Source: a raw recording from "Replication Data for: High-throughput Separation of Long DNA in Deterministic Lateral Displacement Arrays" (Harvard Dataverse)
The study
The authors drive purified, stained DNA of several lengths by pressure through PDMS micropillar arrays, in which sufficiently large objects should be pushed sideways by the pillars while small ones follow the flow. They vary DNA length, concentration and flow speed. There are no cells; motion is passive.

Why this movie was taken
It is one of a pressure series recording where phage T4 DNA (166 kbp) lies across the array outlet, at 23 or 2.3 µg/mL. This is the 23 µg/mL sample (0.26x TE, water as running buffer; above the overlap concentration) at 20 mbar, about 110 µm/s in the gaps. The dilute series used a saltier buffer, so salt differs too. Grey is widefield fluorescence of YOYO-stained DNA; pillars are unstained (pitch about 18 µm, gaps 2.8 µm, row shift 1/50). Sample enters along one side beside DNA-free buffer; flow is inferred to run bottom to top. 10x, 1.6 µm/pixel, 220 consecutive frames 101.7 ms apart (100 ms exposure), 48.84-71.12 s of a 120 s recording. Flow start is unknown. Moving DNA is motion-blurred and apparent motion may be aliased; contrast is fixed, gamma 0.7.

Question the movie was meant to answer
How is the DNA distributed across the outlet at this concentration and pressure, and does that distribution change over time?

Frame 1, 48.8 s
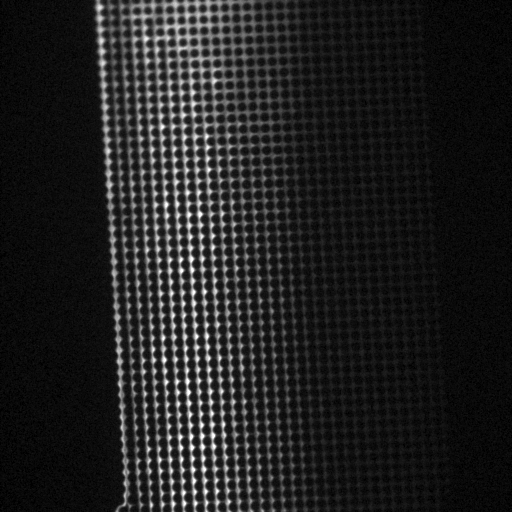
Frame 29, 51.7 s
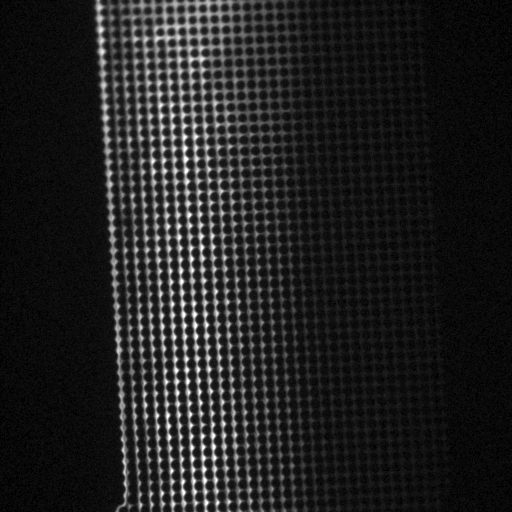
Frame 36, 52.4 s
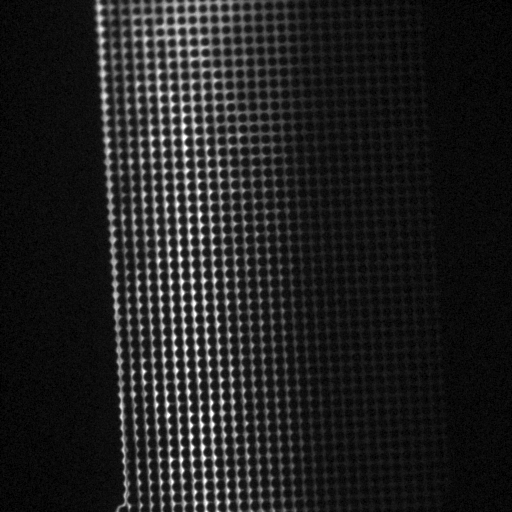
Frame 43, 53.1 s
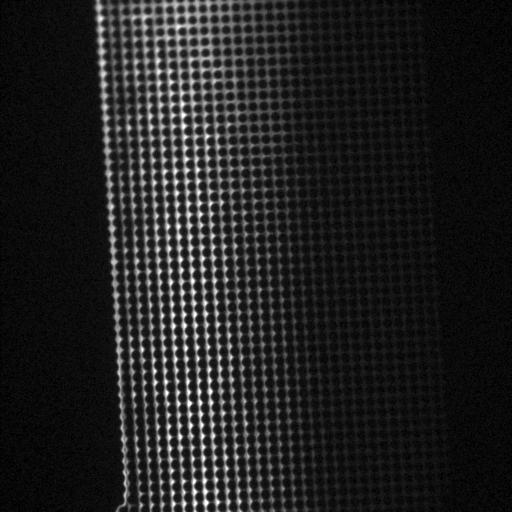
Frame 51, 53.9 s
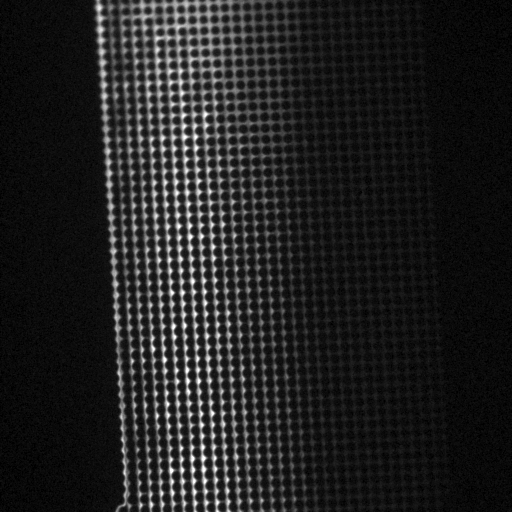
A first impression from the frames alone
DNA in the peak lanes slows by about half while nearby thin-lane DNA stays fast: is flow diverted, or does DNA lag behind the fluid?. Earlier notes measured about 64 µm/s upstream in the peak lanes and 25-50 µm/s near the exit. A patch in the thin lanes moved at 70-85 µm/s between frames 43 and 58. Established: an incompressible fluid in a uniform array cannot slow persistently in some lanes unless flow is redistributed or uses more of the cross-section. Inference: crowded DNA may locally raise resistance and send fluid into thinner lanes or the far half. Alternatively, coils may lag behind the fluid by exchanging with slow spaces between pillars. These are different kinds of DNA-flow feedback, and DNA brightness alone cannot separate them.

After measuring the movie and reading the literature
Crowded DNA slows where sheltered spaces fill
In one movie, the crowded DNA stream advances at about half its earlier speed near the exit of a pillar array, just where the sheltered spaces between pillars fill with DNA, and DNA in the sparse half does not measurably speed up, so DNA being held up fits better than most of the fluid being steered away, although fluid speed itself was not measured.

Two tests that would decide the question could not be run: fluid speed was not recorded (no beads), and molecules in the crowded lanes were not tracked singly. What follows is one movie's DNA pattern.

The question was whether crowded DNA slows because fluid is steered elsewhere, or because DNA falls behind the fluid. The slowing is real. With a correlation method matched to the pillar lattice and checked on simulations, the bulk pattern in lanes 7-11 falls from 67-75 to 36-37 µm/s over the last 100-150 pixels; lanes 5-6 fall by a fifth and thin lanes 1-2 stay near 70. It is present in both halves of the movie. The wall lane also slows.

Diversion looked good at first: lane speeds summed to a nearly constant total. That table had hand-set entries, and its far-lane rise came from a changing mix of slow and fast components. Brief pulses in the far half change by -4±8 µm/s, against about +18 expected from the table. A gain of up to about 10% remains possible.

Three results favour lag. In 3 of 3 slowed lane groups, slow fluctuations lose 30-52% of speed but brief pulses 8-17%; fluid slowed as a whole should slow both alike. Spaces between rows fill in the same zone and follow the lane on their left by 0.2-0.3 s in 6 of 6 tests, with no such relation upstream. In the dilute movie at the same pressure, DNA at about 55 and about 116 µm/s coexists in 3 of 3 T4-rich lane groups, so bright DNA can lag twofold; that the fast DNA marks the fluid is inference.

Against this, a second short-pulse estimator is noisy (81±8 and 62±9 in lanes 7-11), lanes 13-16 have filled spaces without measured slowing, bands differ upstream as well, and surviving pulses may come from the faster part of the zone. Dilute coils also slow towards the top, so crowding is not shown to be the cause; salt differs too. The full pattern repeats in 0 of 1 speed-testable movies. The 1000 mbar concentrated movie shows filling in the same part of the field, so exit geometry may set the place.

The source paper, the nearest opened, describes DNA blobs in low-flow areas between rows and calls the stream stable at neighbouring speeds; the passages read have no local speed map. Later papers from that group describe dead zones and accumulation in vortices. What is left is a modest new case of known ingredients.

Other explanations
(1) Diversion of fluid into the far half as main cause: about 25%. For: edge shift to the right, brief pulses also lose 8-17%. Against: far lanes -4±8 µm/s; a gain of up to about 10% cannot be excluded. Lag and a small diversion may coexist. (2) Exit geometry or transverse flow sets where filling begins: about 40% as a trigger, compatible with either. For: same part of the field fills at 1000 mbar, and dilute coils also slow towards the top. Against: no matching edge shift in 3 of 3 dilute movies, but these are offset by about 55 px and vignetted. (3) Channel depth change: <5%, thin lanes 1-2 keep their speed. (4) Aliasing or tracking artefact for the bulk slowing: <5%. (5) Defocus: about 5%; pillars stay dark and sharp at the top. (6) Salt and concentration differ together between series, so crowding as the cause is untested.

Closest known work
Nearest: PMC9611613 (opened, source): DNA blobs in low-flow areas between rows, same device; no local speed in what was read. PMC10603618 (opened, passages): concentrated lambda DNA in pillar arrays, stable DNA-depleted dead zones at low flow, then vortices and waves with DNA accumulating in vortices, possible feedback by local viscosity; calls for particle tracking. Differs: triangular pillars, mm/s waves, no speed map. PMC10893274 (opened, part): stagnant zones, accumulation and shedding in three array types; no retardation measured. PMC12177873 (abstract opening only): size-dependent particle speed in DLD pillar columns; particles, not DNA. Left as new: a lane-by-row DNA speed map, with about twofold slowing in 5 lanes coinciding with delayed filling of the spaces, in one movie.

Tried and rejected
(a) A first flux balance favoured diversion: lane-summed speed nearly conserved (2527 upstream, 2479 near exit), lanes 0-12 falling 935 -> 666, far lanes rising 1592 -> 1813. Rejected as evidence: some top-zone entries were hand-set where the estimate was unstable, and the far-lane rise reflects a changing mix of slow and fast components (lanes 14-17 slow band 65 at the bottom, short pulses 104-109 there at y200-494). (b) Conserved signal flux uses the same speeds, so it is not independent. (c) Pixel-level correlation locked onto 71, 99, 113 µm/s; replaced. Whole-pitch speeds in checks still cluster (69, 87, 104, 115) from interpolating frame lags, so small differences there are not used. (d) 50 mbar jumped between 173 and 260. (e) Range-limited fast estimates in dilute 20 mbar scatter 85-146 outside the bottom zones. (f) Transfer from space to the right-hand lane: lags of -2 to 0 frames, mostly within error of 0, and similar upstream; not claimed. (g) Dilute space filling is background-limited. (h) The patch of frames 43-58 was not tracked alone; lanes 1-2 give 72-78 in short pulses, consistent with 70-85.
Could processing have made it? Motion blur (100 ms exposure) and gamma weaken brief pulses but do not halve a bulk speed in some lanes only; the excerpt covers 22 of 120 s, so persistence beyond it is unknown; widefield averaging over depth may mix fast and slow layers and was not tested.

